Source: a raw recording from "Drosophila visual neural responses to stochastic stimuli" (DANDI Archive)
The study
The authors manipulate ion channel expression in single cell types of the fly motion-detection circuit and ask how input timing sets velocity tuning. Direction-selective T4 (light edges) and T5 (dark edges) neurons are imaged in the optic lobe of living Drosophila shown visual stimuli.

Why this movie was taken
It is one of many recordings, not chosen for its content and possibly uneventful. This female (T4T5_GC6f_Slo) is, by its label, a genetic control: slo (potassium channel) overexpression transgene with no target cell type. T4 and T5 express GCaMP6f, brighter as calcium rises. Left: fluorescence. Right: dF/F against each pixel's 25th percentile in this clip, -40.5% (black) to +706.4% (white), so no change is dark grey. Clip 0 to 59.69 s, 195 frames, each averaging 4 raw frames (about 0.31 s at the stated 13 Hz; a 3 Hz header is taken as an error); raw frames 1-780 of 12762. Smoothed 1 px, enlarged 2x; fast events are blurred. Apparently already motion-corrected: black margins and jumps possible. Stripes or uniform flicker are probably stimulus light. Bleaching uncorrected. Stimulus and its times, scale and orientation unknown; no structures labelled.

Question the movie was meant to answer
How does calcium in T4 and T5 neurons of a control fly behave over time during a visual-stimulus session, and where in the field?

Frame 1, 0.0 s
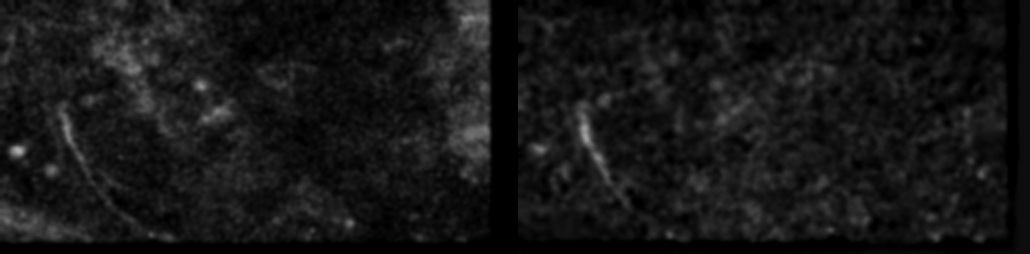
T4 and T5 are the fly's first direction-selective neurons. From other work, T4 dendrites in the medulla compare signals from neighbouring points in visual space carried by ON-pathway inputs such as Mi1, Tm3, Mi4 and Mi9. T5 dendrites do the same in the lobula with OFF-pathway Tm cells and CT1. Differences in input timing let motion in one direction drive the cell best, and axons of both types terminate in four lobula plate layers, one per preferred direction. Slo is a calcium-activated potassium channel that helps repolarise membranes, so overexpressing it in one input could change that timing. Here the transgene has no driver, so the circuit should be close to normal, and GCaMP6f reports calcium in T4 and T5.

At the start, most of the population is near its resting calcium: neuropil is faintly labelled, with a few brighter spots and a stronger patch at one edge, yet dF/F is low and grainy nearly everywhere, including the close-up. The exception is a thin, curved, process-like structure, raised along its upper part. It could be an active neurite, but with one frame, a small shift of a sharp bright edge is equally possible. Nothing yet shows a visual response, and the layers cannot be assigned.

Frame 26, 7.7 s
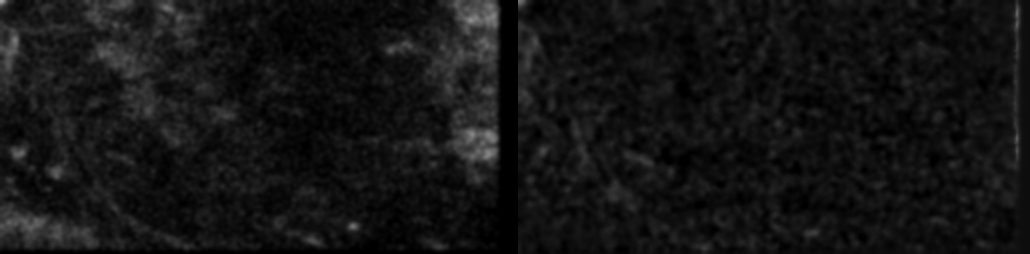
T4 and T5 calcium stays near baseline for most of these 7.7 s: dF/F is low and grainy across nearly the whole labelled population, with no wave or patch of activity that would mark a shared response to motion. The exception is at the very start. The thin curved process loses most of its signal within about 0.9 s, and two spots in the neighbouring neuropil fade with it, while the edge neuropil and small bright spots persist. Losing about half the remaining signal every 0.3 s fits GCaMP6f reporting the end of a brief calcium event, so the process is probably an active neurite. It is faintly visible again by 6.5–7.7 s. Tissue enters at the field's edges as the margin narrows, so some movement of the brain may add to the change.

The bright edge neuropil keeps its strong signal and shows clearer bands, but little dF/F. This probably reflects dense GCaMP6f-filled neurites rather than sustained firing. Stray light in the tissue is steady from about 1 to 7 s, so nothing here suggests a changing screen.

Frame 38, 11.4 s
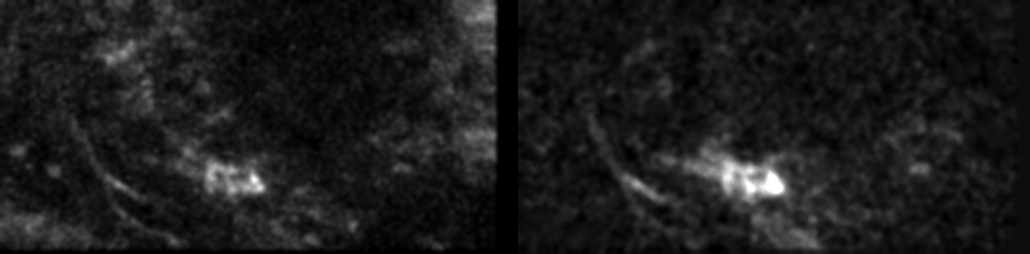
T4 and T5 neurites now show local calcium signals that rise and fall at different times, rather than one response shared by the population. The curved process lights up from 8.0 s. A patch of neuropil brightens from 8.3 s, peaks near 10.2 s and fades by 11.4 s. Deeper spots appear at 8.9 s, peak around 9.2 s and dim. At 11.1 s a beaded line and a short branched fibre become active near the lower border, beside the persistent small spots. By 11.4 s that line has faded and a larger branched cluster next to it, farther into the neuropil, has risen to near the top of the dF/F scale.

The edge neuropil and small spots stay in place through 10.8 s, so drift cannot explain these signals. The tissue background also climbs from about 7.5 s, by a similar amount in dim and bright tissue, and does so at the same time in other flies of the set. It is therefore probably stray light from a brightening screen. T4 is known to signal light-edge motion [PMC6338461], so a bright edge crossing these receptive fields is a good guess for the 11.1–11.4 s step.

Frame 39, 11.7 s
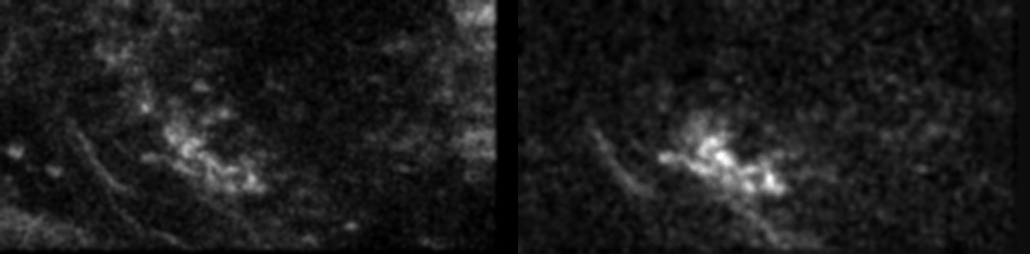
T4 and T5 neurites next to the first cluster are now active too, so calcium is rising along a band of neuropil while the first site declines. Within 0.3 s the cluster's brightest end falls from the top of the dF/F scale and breaks into smaller spots. Neurites at the opposite end, only faintly raised before, become about as bright. The beaded texture probably comes from separate terminals or dendritic branches, each following its own input.

This is the third site in a row, after the line at 11.1 s and the cluster at 11.4 s, and each step has gone the same way into the neuropil. Optic lobe neuropils map visual space onto neighbouring columns, so an edge crossing the eye would recruit adjacent neurites in turn. With stray light still rising, a bright edge is the likely cause, although cell type and layer remain unknown. The small spots that had dimmed at 11.4 s are clear again, the edge neuropil holds its place, and the cluster persists, which argues against a depth shift. Some movement may still contribute, since the short bright stretch of the curved process fades just as quickly.

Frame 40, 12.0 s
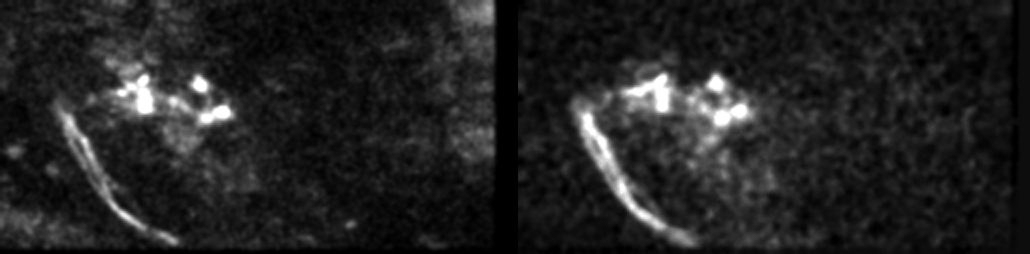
T4 and T5 activity has moved on to the next set of neurites. Within 0.3 s the beaded band drops to a faint haze, while compact spots on its far side reach the top of the dF/F scale. Some of these spots were weakly active near 9 s, so the same neurites can respond slowly and weakly first and then fast and strongly. Each is driven hard only briefly, as expected if an edge crosses its receptive field and passes on to a neighbour's.

The curved process also brightens along its whole visible length, resolving into at least two parallel strands. That fits a small bundle of axons or other connecting fibres, with depolarisation opening calcium channels along it faster than this frame rate can follow. Its upper end lies near the new spots, so both may belong to the same cells, though no continuous link is visible.

The edge neuropil and small spots stay put, so calcium explains this brightening better than drift, although a brief distortion within the frame cannot be excluded.

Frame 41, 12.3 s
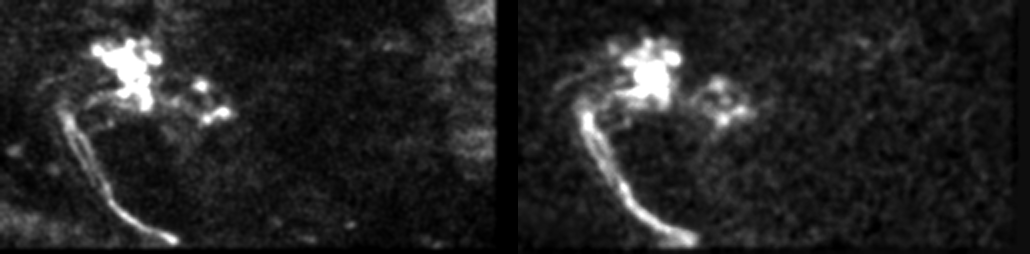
T4 and T5 calcium is now concentrating in one compact arbor, as the spots beside the upper end of the curved process expand within 0.3 s into a dense, lobed cluster at the top of the dF/F scale. Several knob-like swellings at its margin look like terminal boutons or dendritic tips. The newly bright part is the side away from the earlier activity, which goes from near rest to strongly active, while the separate group of spots behind it is already dimming. The front therefore still advances in the same direction, recruiting tightly packed neighbours or further branches of the same cells. The two sites probably belong to different cells with their own inputs.

The process stays bright, its strands separate above and merged below, and peaks together with the arbor's core. Faint fibres now curve from its upper end toward the arbor, strengthening the idea that the bundle serves these cells, though the link remains incomplete. Edge neuropil holds its place, arguging against sideways drift.

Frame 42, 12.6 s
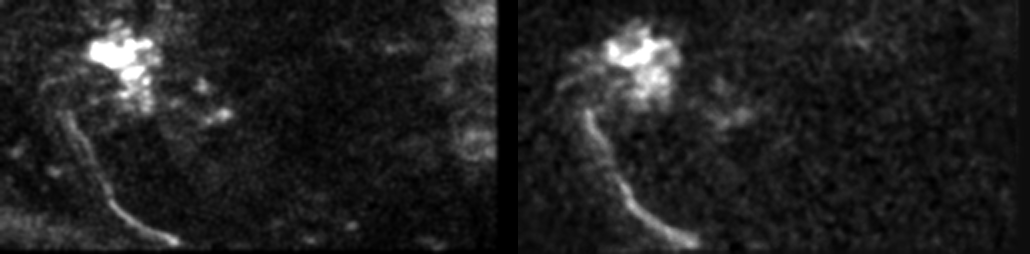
T4 and T5 calcium is falling in most of the arbor while one side of it becomes active, so this site is probably not a single unit. Within 0.3 s the core and the side facing the separate group drop from the top of the dF/F scale to intermediate levels. Branches on the opposite side, only partly raised before, brighten into a continuous band. The separate group has lost about three quarters of its signal. Activity has thus moved on in the same direction as in the previous steps, as staggered input from a moving edge would produce, and stray light from the probably brightening screen remains high.

The curved process dims along its whole visible length, to about half in 0.3 s. The arbor's core, which peaked with it, falls almost as fast. The process is therefore timed with the core rather than with the last-recruited band, and may belong to the core's cells, while the band's fibres may run elsewhere. Edge neuropil remains visible in place, although a small depth shift could contribute to the dimming.

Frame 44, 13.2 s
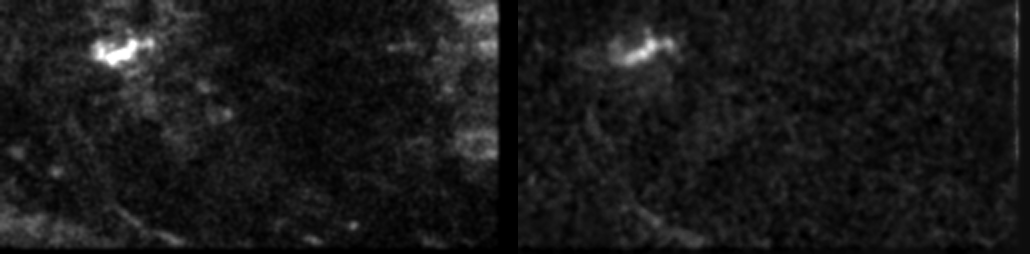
T4 and T5 calcium is now subsiding, and no new site takes over, so this bout of activity is probably ending. The arbor lobe nearest the separate group falls to a haze by 12.9 s and close to baseline by 13.2 s, while the last-recruited band shrinks more slowly to a few beaded branches. The sites thus decline in roughly the order they rose, as staggered input would predict. The band also loses only about a third of its signal each 0.3 s, against a half or more elsewhere, so it may be driven a little longer or clear calcium more slowly.

The curved process and the fibres leading toward the arbor fade almost completely before the band does, but they peaked earlier and decline at about the same pace as the arbor's core. Their earlier fade therefore needs no special clearance in thin neurites. The pace fits GCaMP6f decay once calcium entry stops. A moving edge has probably left these receptive fields. Edge neuropil and small spots stay in place, so sideways drift explains little of the loss.

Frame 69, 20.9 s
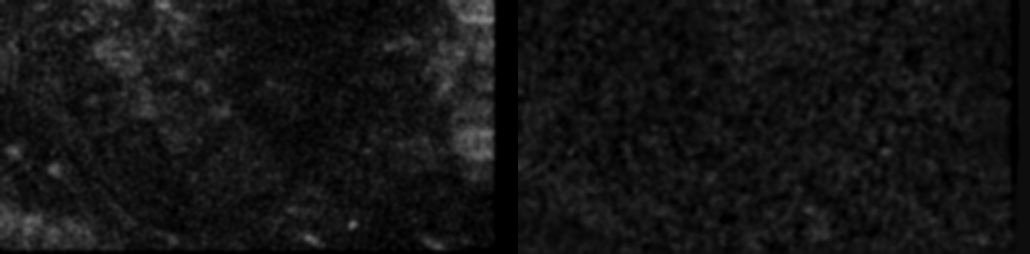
T4 and T5 calcium in the large arbor has returned to rest, and a smaller, weaker bout has come and gone elsewhere. The arbor's last bright band reaches baseline by 14.5 s and does not rekindle, so the earlier activity was a discrete event. Its dim resting neuropil stays in place, as do faint strands of the curved process at 20.9 s. Its fade therefore reflects calcium clearance rather than loss of focus.

Near the persistent small spots, a patch of neurites rises from about 16 s. A second site nearer the edge neuropil is strongest by 18.5 s while the first stays active; both dim at 19.7–20.3 s and are nearly at baseline by 20.9 s. These sites stay moderately active for some 3 s, far longer than neurites in the 12 s sweep, and stray light is nearly steady until about 20 s. They are therefore more likely under weak, sustained drive, or active without a stimulus, than crossed by an edge. The lower amplitude could also mean neurites only partly in the optical section.

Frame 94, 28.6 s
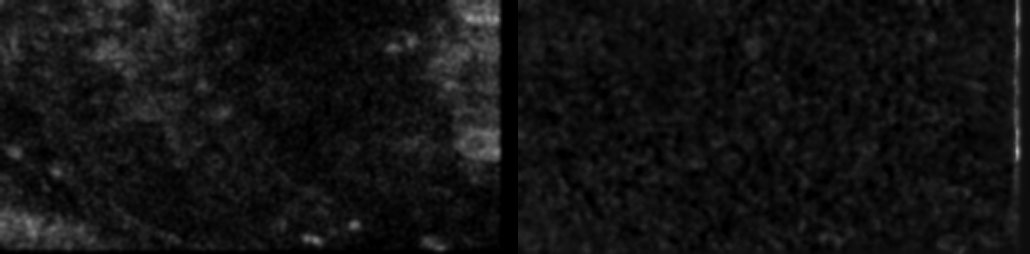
T4 and T5 neurites produce another sweep, then a single event. After rest through 22.2 s, beaded neurites near the small spots rise at 23.1 s. By 23.4 s the next neurites along and a patch beside the edge neuropil are raised. At 23.7 s a branched patch in the opposite neuropil begins to glow, and at 24.0 s it becomes a compact arbor reaching the top of the dF/F scale, the strongest activity of this bout. At 24.6 s, as that arbor fades to dim branches, a knobbed cluster beyond it is brightest. Both are at rest by 26.2 s.

Recruitment crosses the neuropil in about 1.5 s, in the same direction as at 11–12.6 s but largely through other neurites. Stray light falls from about 20.5 to 25.5 s, so the screen is probably darkening. A dark edge driving T5 would fit, though the cell type is not shown.

At 27.4 s a single short, curved neurite lights up alone and is gone by 28.6 s, after the light has settled. Edge neuropil and small spots persist throughout, so these are probably calcium transients.

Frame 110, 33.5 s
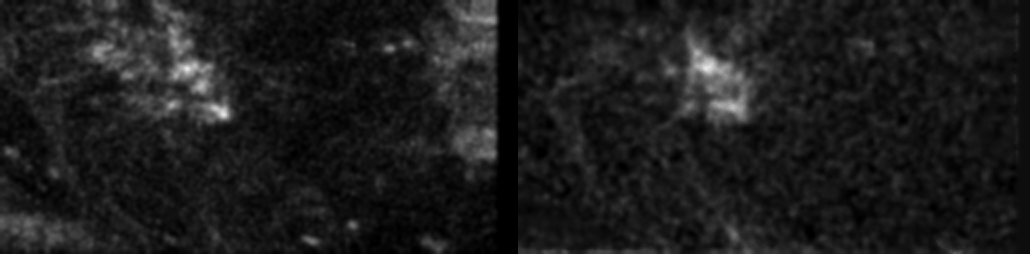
T4 and T5 neurites begin another local bout, and its build-up is visible. A persistent small spot near the lower border brightens briefly around 30.8 s. From about 31.7 s the curved process is faintly raised, and by 32.3–32.6 s a short neurite and round spot in the main neuropil, the ones weakly active near 9 s, form a small knobbed cluster. At 33.2 s neurites at the neuropil's opposite, upper side become active, and by 33.5 s calcium has reached a larger, beaded patch extending from there toward the cluster, with dF/F high but uneven. The process has already dimmed.

The front thus enters from the side where the 11–12.6 s and 23–24.6 s sweeps ended, so it is advancing the opposite way. Stray light has been climbing since about 31 s, as it did from 7.5 s, so the screen is probably brightening again, perhaps with an edge moving in the opposite direction. The edge neuropil blurs and shifts slightly at 33.5 s, so movement may add to the process's dimming, but hardly explains so bright a cluster.

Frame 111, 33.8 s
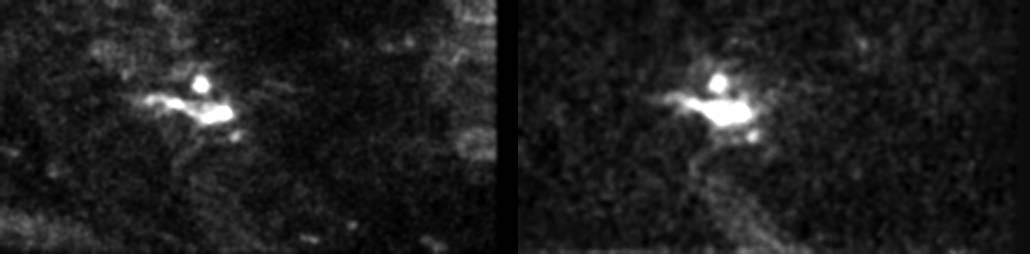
T4 and T5 activity narrows from a broad patch to a few intensely active neurites. Within 0.3 s the beaded patch falls to a haze, while an elongated cluster along its lower border, a round spot just above it and a smaller spot below jump to or near the top of the dF/F scale. Slow filling of the same cells is unlikely, since the upper branches lose calcium as the lower ones gain it; the neurites probably have separate inputs. The elongated cluster and round spot occupy the site of the separate group that fired at 12.0 s, when the front was moving the other way. Either one neurite answers both directions, or neighbours with different preferences overlap here.

A faint bundle of fibres below the cluster also rises, its upper end curving toward it. These may be axons of the active cells, though the link is incomplete. Edge neuropil stays in place, but it and some small spots look dimmer, so a depth shift may exaggerate the patch's loss. The switch continues the front that began at 33.2 s, under rising stray light, so a moving bright edge is the likelier cause.

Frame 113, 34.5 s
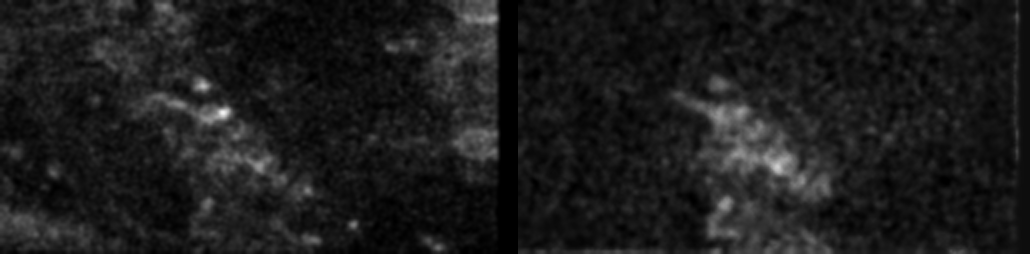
T4 and T5 calcium moves on past the bright cluster into neurites beyond it, then weakens. By 34.2 s the elongated cluster and round spot are already declining, while a short rod-like neurite and forked branches on the side toward the fibre bundle rise from near baseline. By 34.5 s the first sites are only modestly raised, and a dimmer, beaded haze reaches farther along the same diagonal. From 33.2 s onward recruitment has proceeded in one direction, opposite to that of the 11–12.6 s sweep. Staggered input to neighbouring columns from a bright edge moving the other way would explain both.

The fibre bundle stays raised and shows separate strands as its neighbouring branches activate, then loses definition. A small knob and diffuse signal appear beside it, so some of this tissue may be arbor as well as connecting fibres. Edge neuropil and small spots hold their places, favouring rapid calcium clearance over sideways drift; brief movement or a depth shift could still explain the blurred texture.

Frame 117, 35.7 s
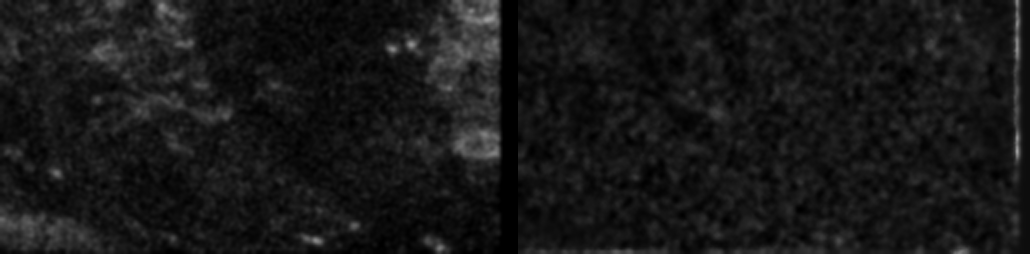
T4 and T5 calcium falls back toward rest, ending the bout that began near 32 s. Most of the beaded haze is lost by 34.8 s, leaving a few spots at the far end of the diagonal. Slightly beyond them, thin neurites are weakly raised at 34.8–35.1 s and then fade, so recruitment may have reached a little farther before input stopped.

The bright cluster's earlier site keeps a weak signal through 35.4 s, outlasting neurites that rose after it. Sites therefore do not simply shut off in the order they started: a higher peak probably leaves a longer tail of calcium to clear, or of GCaMP6f to release it.

Thin branches at that site remain visible at 35.7 s and are probably still slightly above rest, so they have not left the optical section. Paired small spots and edge neuropil sharpen, however, so recovery from a slight depth shift may have hastened the haze's first drop.

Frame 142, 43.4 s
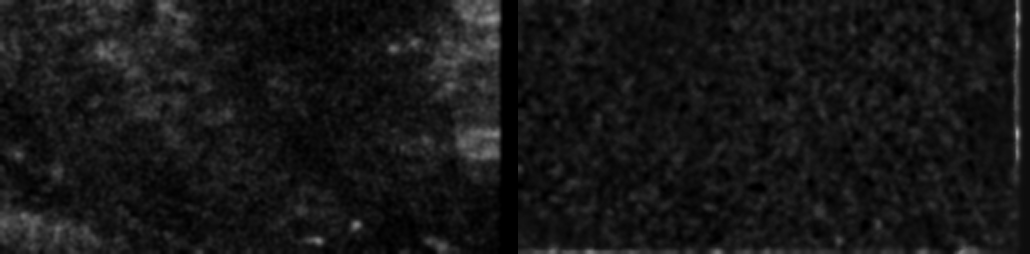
T4 and T5 neurites stay at rest through this interval, the longest quiet stretch since activity began near 8 s. dF/F remains low and grainy across the neuropil, including the sites of the earlier bouts, although a very brief transient could have been missed. T4 and T5 are known to signal motion of their preferred direction and polarity [PMC6338461]. Stray light stays high and steady throughout, in this fly as in others of the set, so the screen is probably bright but unchanging. A silent population then fits cells that report moving edges rather than brightness itself.

The thin branches left from the last bout lose definition by 38–39 s and merge into dim neuropil by 43.4 s, as the tail of calcium or GCaMP6f decay ends. The edge neuropil stays bright without raised dF/F, but its ring-like patch fills in and the paired spots soften, so a slight depth shift may also contribute.

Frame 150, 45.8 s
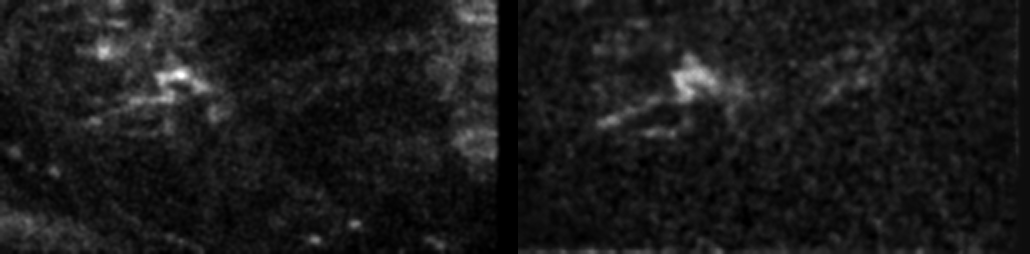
T4 and T5 neurites break their silence of roughly 9 s with another abrupt local bout, in the neuropil opposite the edge neuropil. The population is at rest through 44.9 s. At 45.2 s a knobbed patch on the neuropil's upper side, the one last active at 24.6 s, begins to rise, and by 45.5 s a compact arbor beside it, with swellings that are probably boutons or dendritic tips, is strongly active. In other flies of the set stray light starts to fall at about 44.5–46 s, so the pause probably reflected a static screen and a dark edge may now be entering.

By 45.8 s calcium in the brightest swellings and in the patch has dropped, while branches on the arbor's far side, the outer stretch of a thin process and a separate short strand brighten. This process appears to join the arbor directly, a clearer link than in earlier bouts, though overlap in depth could mimic it. Depolarisation spreads far faster than this delay, so staggered input or slower local calcium entry is likelier.

Faint neurites toward the edge neuropil also begin to rise. Landmarks nearly hold position, but slight movement may reshape the arbor.

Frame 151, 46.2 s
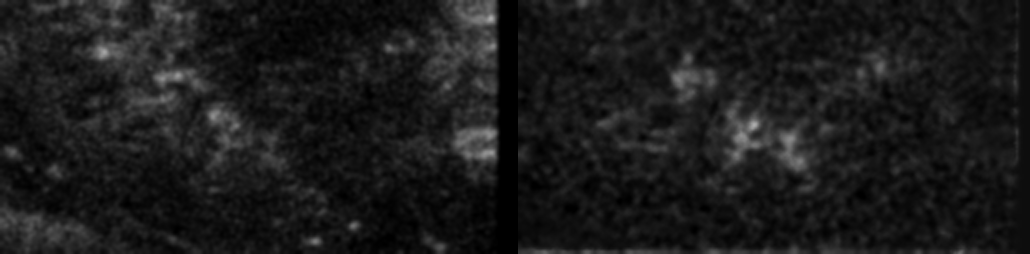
T4 and T5 activity jumps to new neurites between the first arbor and the middle of the field. Within 0.3 s two beaded clusters, only faintly raised or at baseline before, reach moderate dF/F, while the first arbor falls to a weaker, broken outline. The clusters lie side by side with a dim gap between them, so they are probably neighbouring groups of terminals or dendritic branches with separate inputs of similar timing.

From the patch at 45.2 s through the arbor to these clusters, the centre of activity has moved steadily one way, as a moving edge would produce. The thin process and the arbor each lose about half their signal in this step, so the process may share the arbor's input and shows no sign of faster clearance.

Toward the edge neuropil, the faint neurites remain only weakly raised, so the suggested recruitment there has not grown. The paired small spots hold position, but the edge neuropil's ring-like patch sharpens, so a slight depth shift may contribute.

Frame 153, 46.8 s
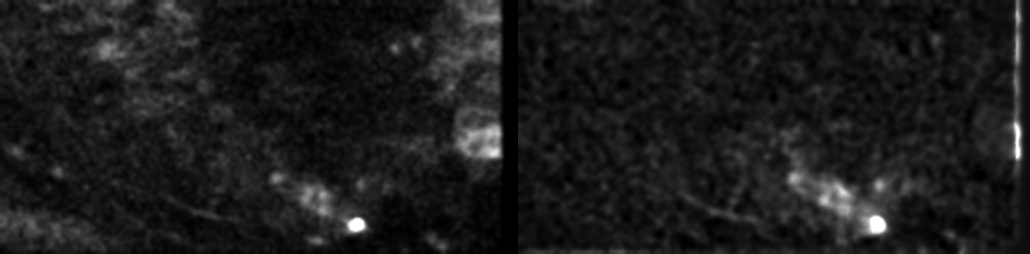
T4 and T5 calcium now sweeps along the neuropil, reaching neurites progressively farther from the first arbor. By 46.5 s the nearer of the two clusters fades while the farther one lengthens into a chain of bright, bouton-like swellings. By 46.8 s the chain's near end is almost at baseline and its far end is still active. Each step since 45.2 s has run the same way, as at 33.2–34.5 s and opposite to the 11–12.6 s and 23–24.6 s sweeps. This fits staggered input to neighbouring columns from a moving edge. Other flies' stray light is falling by now, so it is probably a dark edge.

Just past the chain, a persistent small spot begins to rise at 46.5 s and tops the dF/F scale at 46.8 s. It is therefore not just a passive landmark, as smaller rises near 11.1 and 30.8 s suggested, and may be a large bouton or a neurite cut across. A similar spot beside it barely changes, so the slight sideways shift cannot explain this. A thin curved process also rises, while the faint neurites toward the edge neuropil return to rest.

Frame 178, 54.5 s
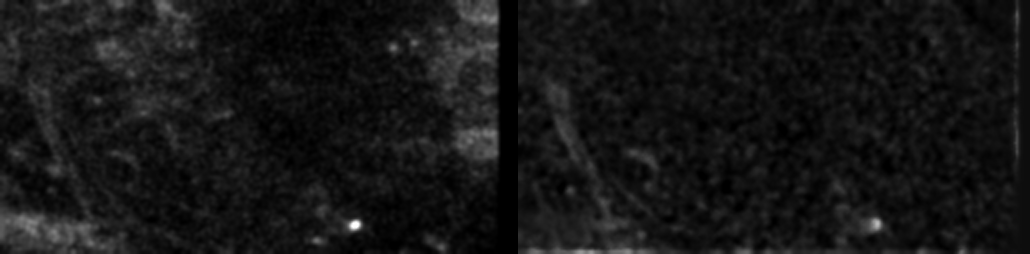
T4 and T5 calcium clears after the sweep, and the population rests for several seconds before activity restarts at scattered sites. The beaded chain and the bright spot are almost at baseline by 48.0 s with no new site beyond them, so the wave stopped there or left the optical section. Stray light falls to a low, steady level by about 49.5 s, so the screen is probably dark. From 52.6 s a short curved neurite lights up alone; it lies where the 27.4 s event did, and each followed a fall in light by a few seconds, so it is probably the same neurite responding again. It is still faintly raised at 54.5 s.

By then a long process has also risen along its length as parallel strands, probably a fibre bundle, with no bright arbor visible beside it. Its active cells may arborise outside this plane. The small spot becomes moderately active again, with faint branches beside it, confirming repeated calcium transients there.

These sites are far apart and the light is steady, so one moving edge explains them less easily than separate inputs or spontaneous activity. The edge neuropil loses its banding and the lower border brightens, so movement in depth may contribute to the bundle's appearance.

